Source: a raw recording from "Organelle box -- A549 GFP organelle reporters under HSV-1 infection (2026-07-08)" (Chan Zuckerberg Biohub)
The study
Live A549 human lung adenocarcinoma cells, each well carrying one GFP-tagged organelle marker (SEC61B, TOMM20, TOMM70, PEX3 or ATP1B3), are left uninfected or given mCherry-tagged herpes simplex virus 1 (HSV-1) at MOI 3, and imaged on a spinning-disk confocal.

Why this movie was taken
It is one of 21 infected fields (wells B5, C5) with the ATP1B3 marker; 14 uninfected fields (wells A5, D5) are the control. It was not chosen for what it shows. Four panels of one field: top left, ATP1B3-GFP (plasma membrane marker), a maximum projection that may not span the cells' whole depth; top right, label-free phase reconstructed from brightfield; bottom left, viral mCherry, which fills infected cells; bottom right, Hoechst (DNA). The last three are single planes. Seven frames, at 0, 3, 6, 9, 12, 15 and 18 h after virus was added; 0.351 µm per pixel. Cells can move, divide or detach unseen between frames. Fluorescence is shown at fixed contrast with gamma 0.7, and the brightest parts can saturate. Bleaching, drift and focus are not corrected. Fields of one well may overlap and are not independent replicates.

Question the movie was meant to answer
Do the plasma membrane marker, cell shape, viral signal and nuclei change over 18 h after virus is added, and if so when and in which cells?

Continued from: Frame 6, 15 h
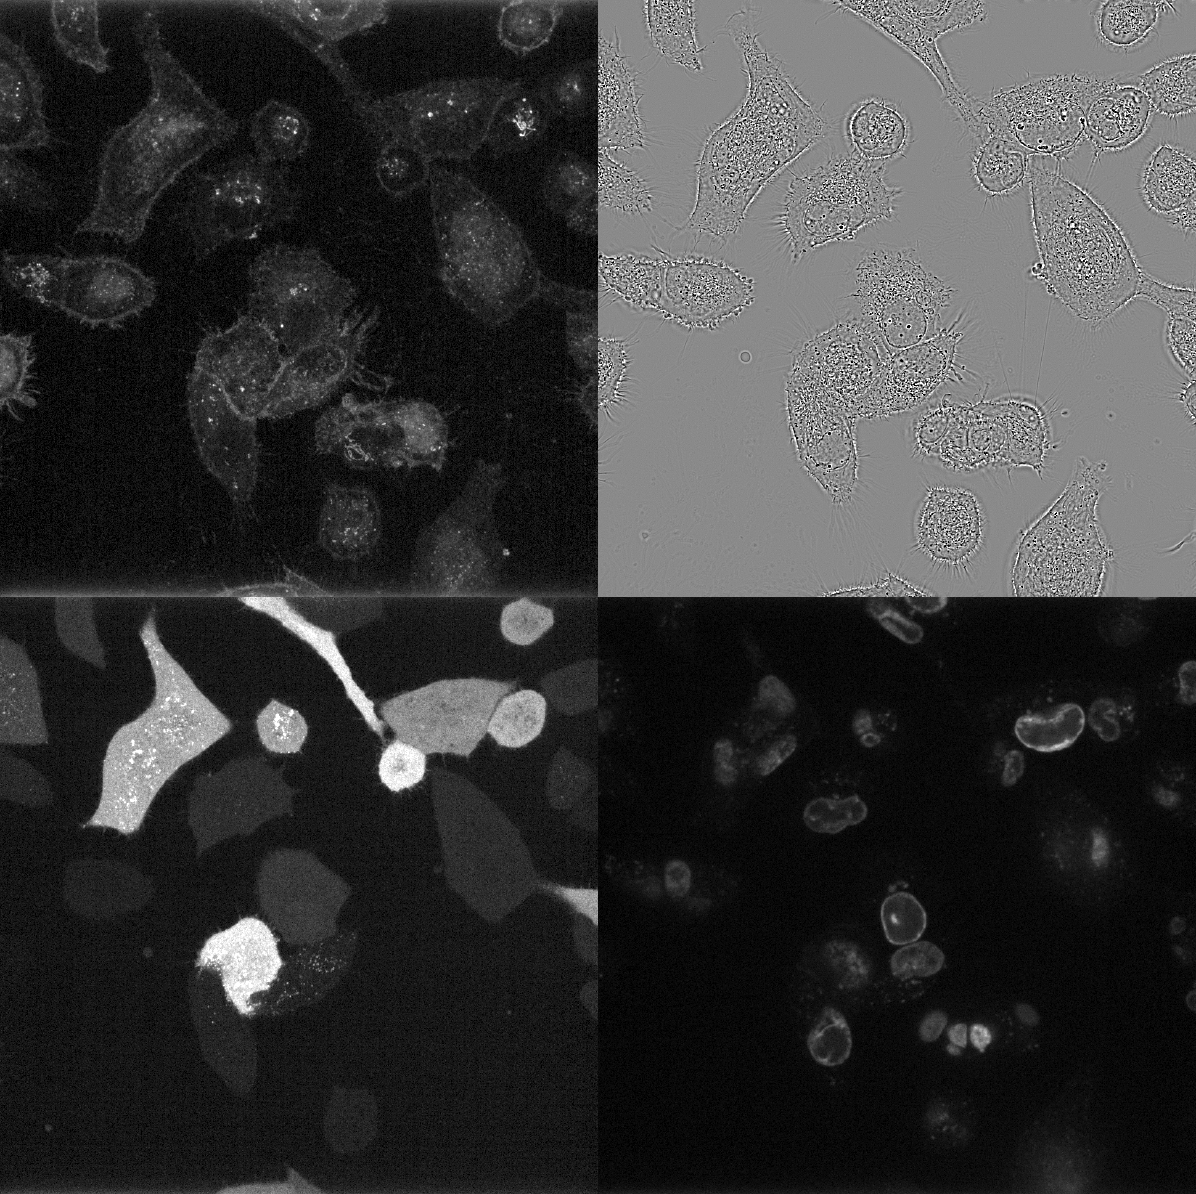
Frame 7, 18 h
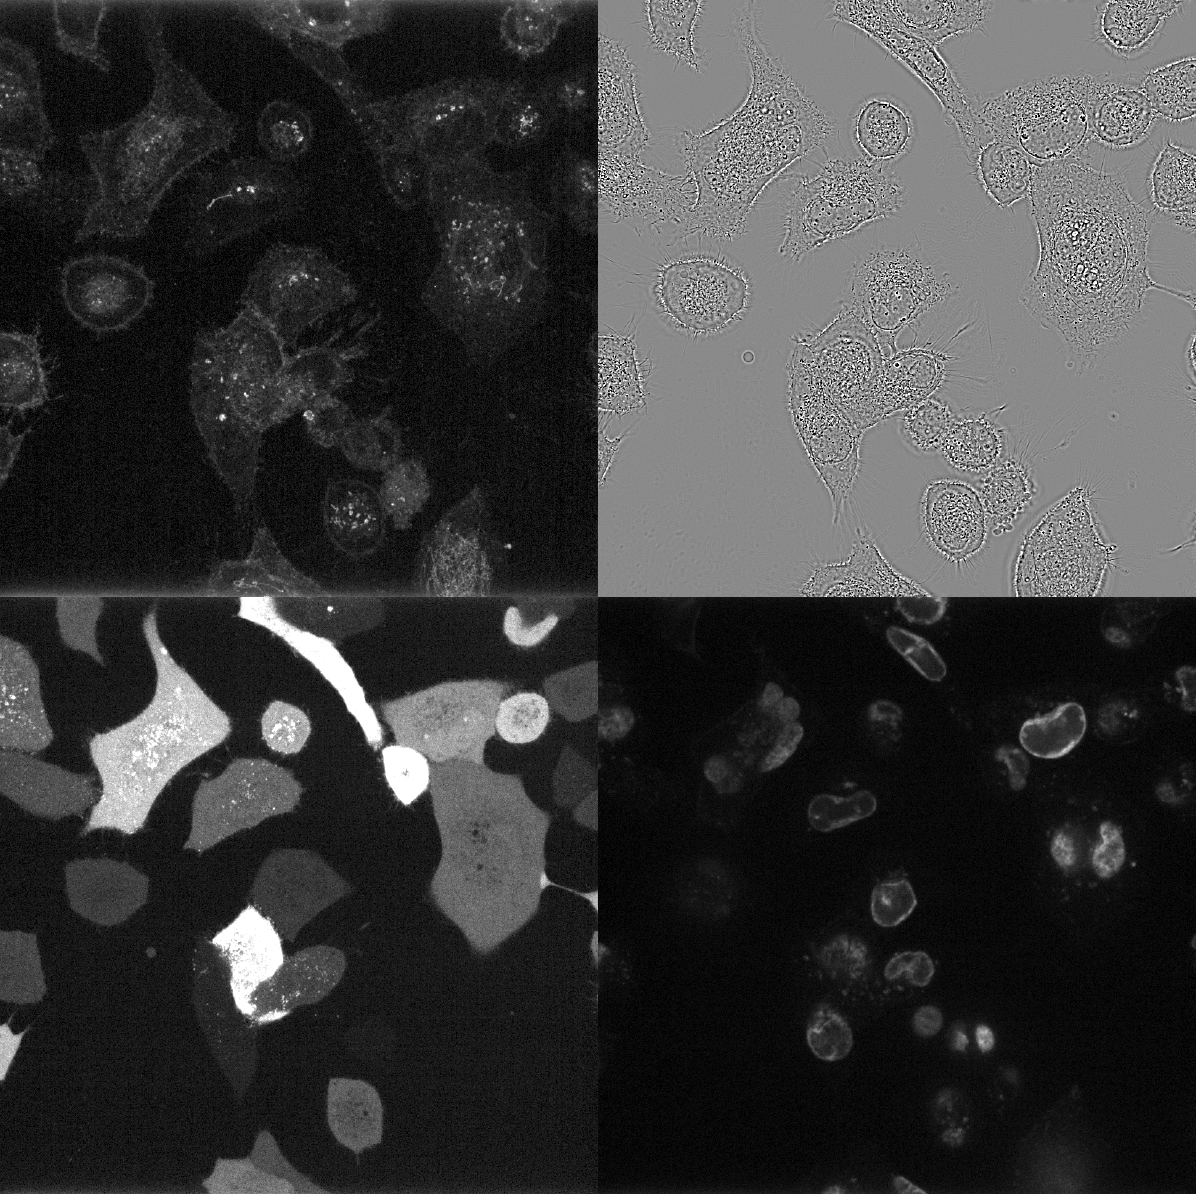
Viral expression is now accelerating in the late group while several early positives level off, as expected if cells follow similar courses from different starts. mCherry rises five- to ninefold in the spiky cell, the round bottom cell and the elongated right-hand cell, but changes little in the upper-right pair, the top-right round cell and the central cell. The central cell levels off several-fold below the others, so final expression also differs between cells; the brightest cells saturate and cannot be judged. The elongated cell has re-spread, and the same two bright nuclei it has carried throughout are back in focus, now coarsely clumped, so strong expression requires neither rounding nor an obvious hollow nucleus.

The punctate cell beside the brightest has gained diffuse mCherry and a rimmed, paler nucleus. It is therefore probably expressing virus itself, so uptake alone no longer explains its signal.

ATP1B3 gathers into coarse internal puncta in the elongated and round bottom cells as mCherry climbs, and the spiky cell's clusters become a streak, consistent with altered endosomal or secretory traffic. The mCherry-negative cell at lower right also shows reticular internal marker, so this is not specific to detectable infection.

The collapsed group has loosened into a chain of round cells with condensed nuclei, fitting early death, though they have not disintegrated. One is only just above mCherry background; the rest are essentially negative.

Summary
HSV-1 delivers its DNA to the nucleus, expresses its genes and reorganises the host cell. Here A549 cells began as a spread, dividing sheet with ATP1B3 on surfaces, spiky margins and some contacts (0–3 h). By 6 h many had retracted, opening gaps, with no mCherry visible; cell cover fell from about 85% to 55% by 12 h, while uninfected fields closed their gaps. At 9 h reporter filled about six cells, and some positive and some negative nuclei had hollow interiors or Hoechst-rich rims, consistent with replication compartments displacing chromatin. Early positives brightened by 12 h and several then levelled off; a late group appeared at 15 h and intensified by 18 h, when most cells were positive. Retraction was partly reversible: several cells re-spread, even at high reporter levels. ATP1B3 fell to about 30% of its starting level, while coarse internal patches or puncta formed at different times in different cells, probably reflecting altered membrane traffic. One negative group collapsed by 12 h and persisted as small cells with condensed nuclei. Infection therefore followed staggered single-cell courses, without wholesale lysis by 18 h.

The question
Largely answered for the population, only partly for single cells. All four features change. Shape and ATP1B3 brightness change first, by 6 h, before this field shows any reporter. Two other infected fields dim by 6 h and lose cover by 9 h, whereas three uninfected fields spread further and keep about 75–95% of their ATP1B3 signal to 18 h. Both changes therefore go with virus exposure rather than culture or imaging stress, and bleaching alone does not explain the dimming. Host shutoff is a plausible cause, since in fibroblasts about 30% of cellular mRNA is degraded per hour (PMC7925104), but this movie does not report synthesis. mCherry appears at 9 h, strengthens at 12 h and reaches a late group at 15–18 h. Nuclei are remodelled from 9 h, clearly in the upper-right pair and central cell and later in the spiky cell; rims in some negative cells suggest that remodelling can precede detectable reporter. Within the field, neither shape nor ATP1B3 pattern predicts reporter level: patches appear by 9 h inconsistently, and a negative cell shows reticular internal marker.

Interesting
1. ATP1B3 patches are asynchronous and only sometimes transient: the angular cell's forms at 12 h and disperses, the small round cell's fades at 12 h and partly returns, and one of the upper-right pair keeps its patch from 9 to 18 h, though it shrinks. They may mark endocytic or secretory remodelling; HSV-1 takes its envelope from recycling endocytic membranes (PMC8262985). Confidence is moderate for asynchrony, low for mechanism. Frequent z-stacks with Golgi and endosome markers, plus surface labelling, would test this.

2. The collapsed group stays essentially mCherry-negative with condensed nuclei. Abortive infection, with apoptosis before viral blockers accumulate, could explain it, as could unrelated stress or, for the large nucleus that became two small masses, a division. Confidence is low. Live caspase reporters, caspase inhibition and ICP4 staining would help.

3. Reporter level and nuclear stage come apart. The tapered cell beside the brightest has a strongly hollow nucleus at very low mCherry, while the late elongated cell, binucleate throughout, reaches high mCherry with clumped rather than clearly hollow nuclei. Binucleate cells need not be late, since the early angular cell also contains several nuclear bodies. Confidence is moderate for the mismatch, low for any cause; nuclei may lie outside the single Hoechst plane. Z-stacks with a replication-compartment marker such as ICP8 would test it.

